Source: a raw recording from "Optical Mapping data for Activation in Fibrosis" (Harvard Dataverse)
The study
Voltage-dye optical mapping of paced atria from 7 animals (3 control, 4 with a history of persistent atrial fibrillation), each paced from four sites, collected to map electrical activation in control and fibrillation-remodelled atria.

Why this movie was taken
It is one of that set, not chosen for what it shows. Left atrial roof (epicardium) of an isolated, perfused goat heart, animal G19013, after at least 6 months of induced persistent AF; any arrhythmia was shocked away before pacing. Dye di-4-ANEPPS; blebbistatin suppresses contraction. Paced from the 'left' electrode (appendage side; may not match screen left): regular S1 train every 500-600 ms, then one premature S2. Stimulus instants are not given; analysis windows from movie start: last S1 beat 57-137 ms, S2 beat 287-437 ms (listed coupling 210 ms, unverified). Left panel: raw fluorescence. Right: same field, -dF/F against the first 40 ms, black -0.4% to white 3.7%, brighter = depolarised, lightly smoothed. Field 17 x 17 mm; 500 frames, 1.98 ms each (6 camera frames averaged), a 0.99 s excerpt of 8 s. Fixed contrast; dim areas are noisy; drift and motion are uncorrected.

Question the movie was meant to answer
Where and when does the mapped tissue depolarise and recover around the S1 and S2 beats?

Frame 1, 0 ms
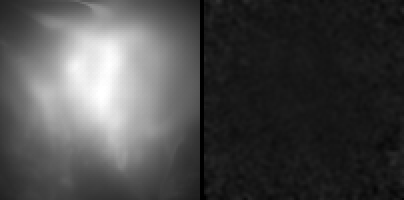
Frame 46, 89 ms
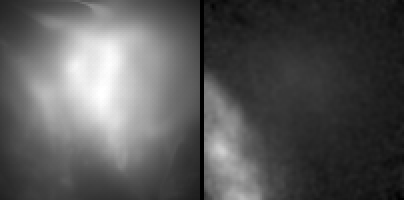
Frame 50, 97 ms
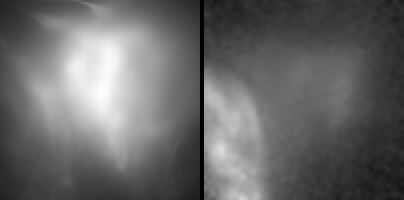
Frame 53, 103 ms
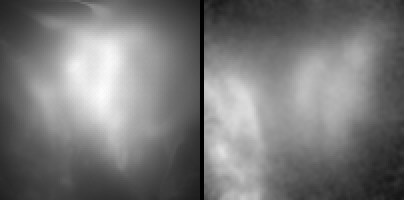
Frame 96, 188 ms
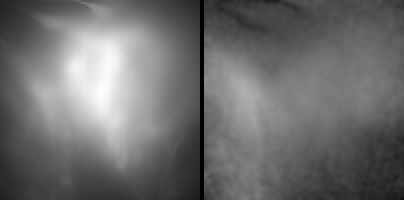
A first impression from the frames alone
Broad roof activation in S1 begins as a detached diffuse glow and does not recur in S2 or the third beat. Seen: at 89 ms a weak diffuse rise sits in the central roof while the strip's front is still short of the border. By 97-103 ms the roof rises almost together, with the far side slightly ahead. In S2 and the third beat the roof instead fires in order from border to band to far side. Inference: during S1 a second input, perhaps a deeper bundle or a parallel path outside the field, reaches the roof. Premature timing may block or delay that input, and the third beat's different origin may not use it. This would be a beat-dependent switch between two routes to the same surface tissue. Established: optical upstrokes blur over depth, so a slow foot fits deep activation but does not prove it.

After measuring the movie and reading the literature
One regular beat lights atrial roof ahead of strip
In one paced goat atrium, the single regular beat on film made the roof brighten softly and almost all at once before the visible surface wave got there, while the two other beats crossed the same roof slowly from one side; a faster, perhaps deeper, route could explain this but depth was not measured.

Two decisive tests cannot be run: nothing here measures depth, and earlier regular beats lie outside the excerpt. The finding rests on one S1 beat, with 0 of 2 later beats in this file and 0 of 5 S1 beats in other animals showing it.

What is seen: the last regular beat enters as a sharp-edged wave in a strip at lower left. Before that wave reaches the border, the roof beyond brightens softly from 83-85 ms; at 89 ms its centre is 35 grey levels up against noise of 1.3. The strip is not its light source: an S2 strip at 79-87 levels leaves the centre at baseline, while S1 at 83-94 has 12-24 there. The delay from strip to roof is 6 ms in S1 and 43 ms in S2. The roof's half-rise spread is 4 ms in S1, 24 ms in S2, 19 ms in the third beat.

Is it detached? In timing, yes: an interior island leads its surroundings by 1.7 ms at 20% rise and 2.7 ms at 30%, beyond null maxima of 0.9 and 1.2. In brightness, not securely: a plateau joins it to the strip, within noise. At 10% rise the roof has no island, and those times fit one wave at 0.73 m/s. A slow foot occurs in all beats, but S1's 10.2 ms foot exceeds the 3.1-8.5 ms that blur from the other beats predicts; the margin can be as small as 1.7 ms.

What is inferred: a fast sub-surface or parallel route in S1, lost or delayed in S2 (0.6). Whether it is a second input or one deep wave is undecided. The third beat, about 350 ms after S2, is still slow in half-rise time (0.19 m/s; 0.35 at 10% rise), but it starts elsewhere. The main rival is ordinary slowing by prematurity.

Could processing create it? Six-frame averaging and 1.4 ms smoothing are short beside a 10 ms foot; one-pixel smoothing is far narrower than the glow; and all beats share them. Baseline division shapes brightness, so amplitude-normalised times were used. Projection is real: light from a volume is summed into one image, so deep and neighbouring tissue cannot be fully separated. Excerpting prevents repetition.

The source paper reports S2 slowing in these goats but no sub-surface analysis in its text. The nearest opened result is two-sided human mapping in which premature beats raise layer asynchrony (PMC7074567). What remains new is one optical example, in one animal, of a possible route change.

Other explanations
1. One ordinary wave at about 0.7 m/s in S1, simply slowed by prematurity in S2. For: t10 plane fit (R2 0.93); S2 slowing in persistent-AF goats is the source paper's main result. Against: interior island at 20-30% rise and S1 foot longer than blur predicts; third beat slow at about 350 ms. About 0.22.
2. Surface entry from outside the field, for example the dim top edge. For: field only 17 mm; the island extends upward at the 50% level (row 20, col 36); other animals have edge islands. Against: at 20-30% it is interior, and no sharp front is seen entering. About 0.12.
3. Light scatter from the strip. For: roof is blurred over millimetres. Against: S2 strip of similar brightness gives about zero at the centre. About 0.03.
4. Motion, drift, averaging or display. Against: see full report. About 0.03.
The third beat is not a like-for-like control: its roof precedes the strip by 19 ms, so its origin differs.

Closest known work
Nearest opened: PMC7074567 (passages): simultaneous two-sided mapping of human atrial extrasystoles; endo-epicardial asynchrony rose by at least 15 ms in 17 of 60. Same: premature beats loosen coupling between layers. Differs: both layers measured directly, mainly right atrium. Left as new: a one-sided optical sign of a possible route change between a regular and a premature beat from the same electrode, in one AF-remodelled goat left atrial roof.
PMC8496790 (opened): same dataset; S2 slowing and direction dependence; surface maps only.
PMC4400155 (opened in passages): rabbit ventricle; optical upstroke split into depth-weighted and lateral-scatter parts. Same principle; near-infrared dye, other tissue.
PMC7047215, PMC11584087 (not opened, abstracts): models of layer dissociation and breakthrough in AF. PMC9390318 (not opened, abstract): programmed atrial extrasystoles, endo-epicardial conduction. Eckstein 2011, goat endo-epicardial dissociation: seen only as a reference in a check.

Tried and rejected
Foot duration alone as a mark of a deep input: rejected, all three beats have it. Brightness detachment with a noise null: not significant. Time-island test with a noise null: positive at 20-30% rise, negative for the roof at 10%. Blurred-surface-wave forward estimate: falls short of the observed S1 foot by 1.7-7 ms. Strip scatter: rejected. Recurrence: 0 of 5 other S1 beats. An earlier-listed interior early site in G19008 S2 was that beat's global earliest point, not a separate island. Last search failed for quota; the literature check is not exhaustive.

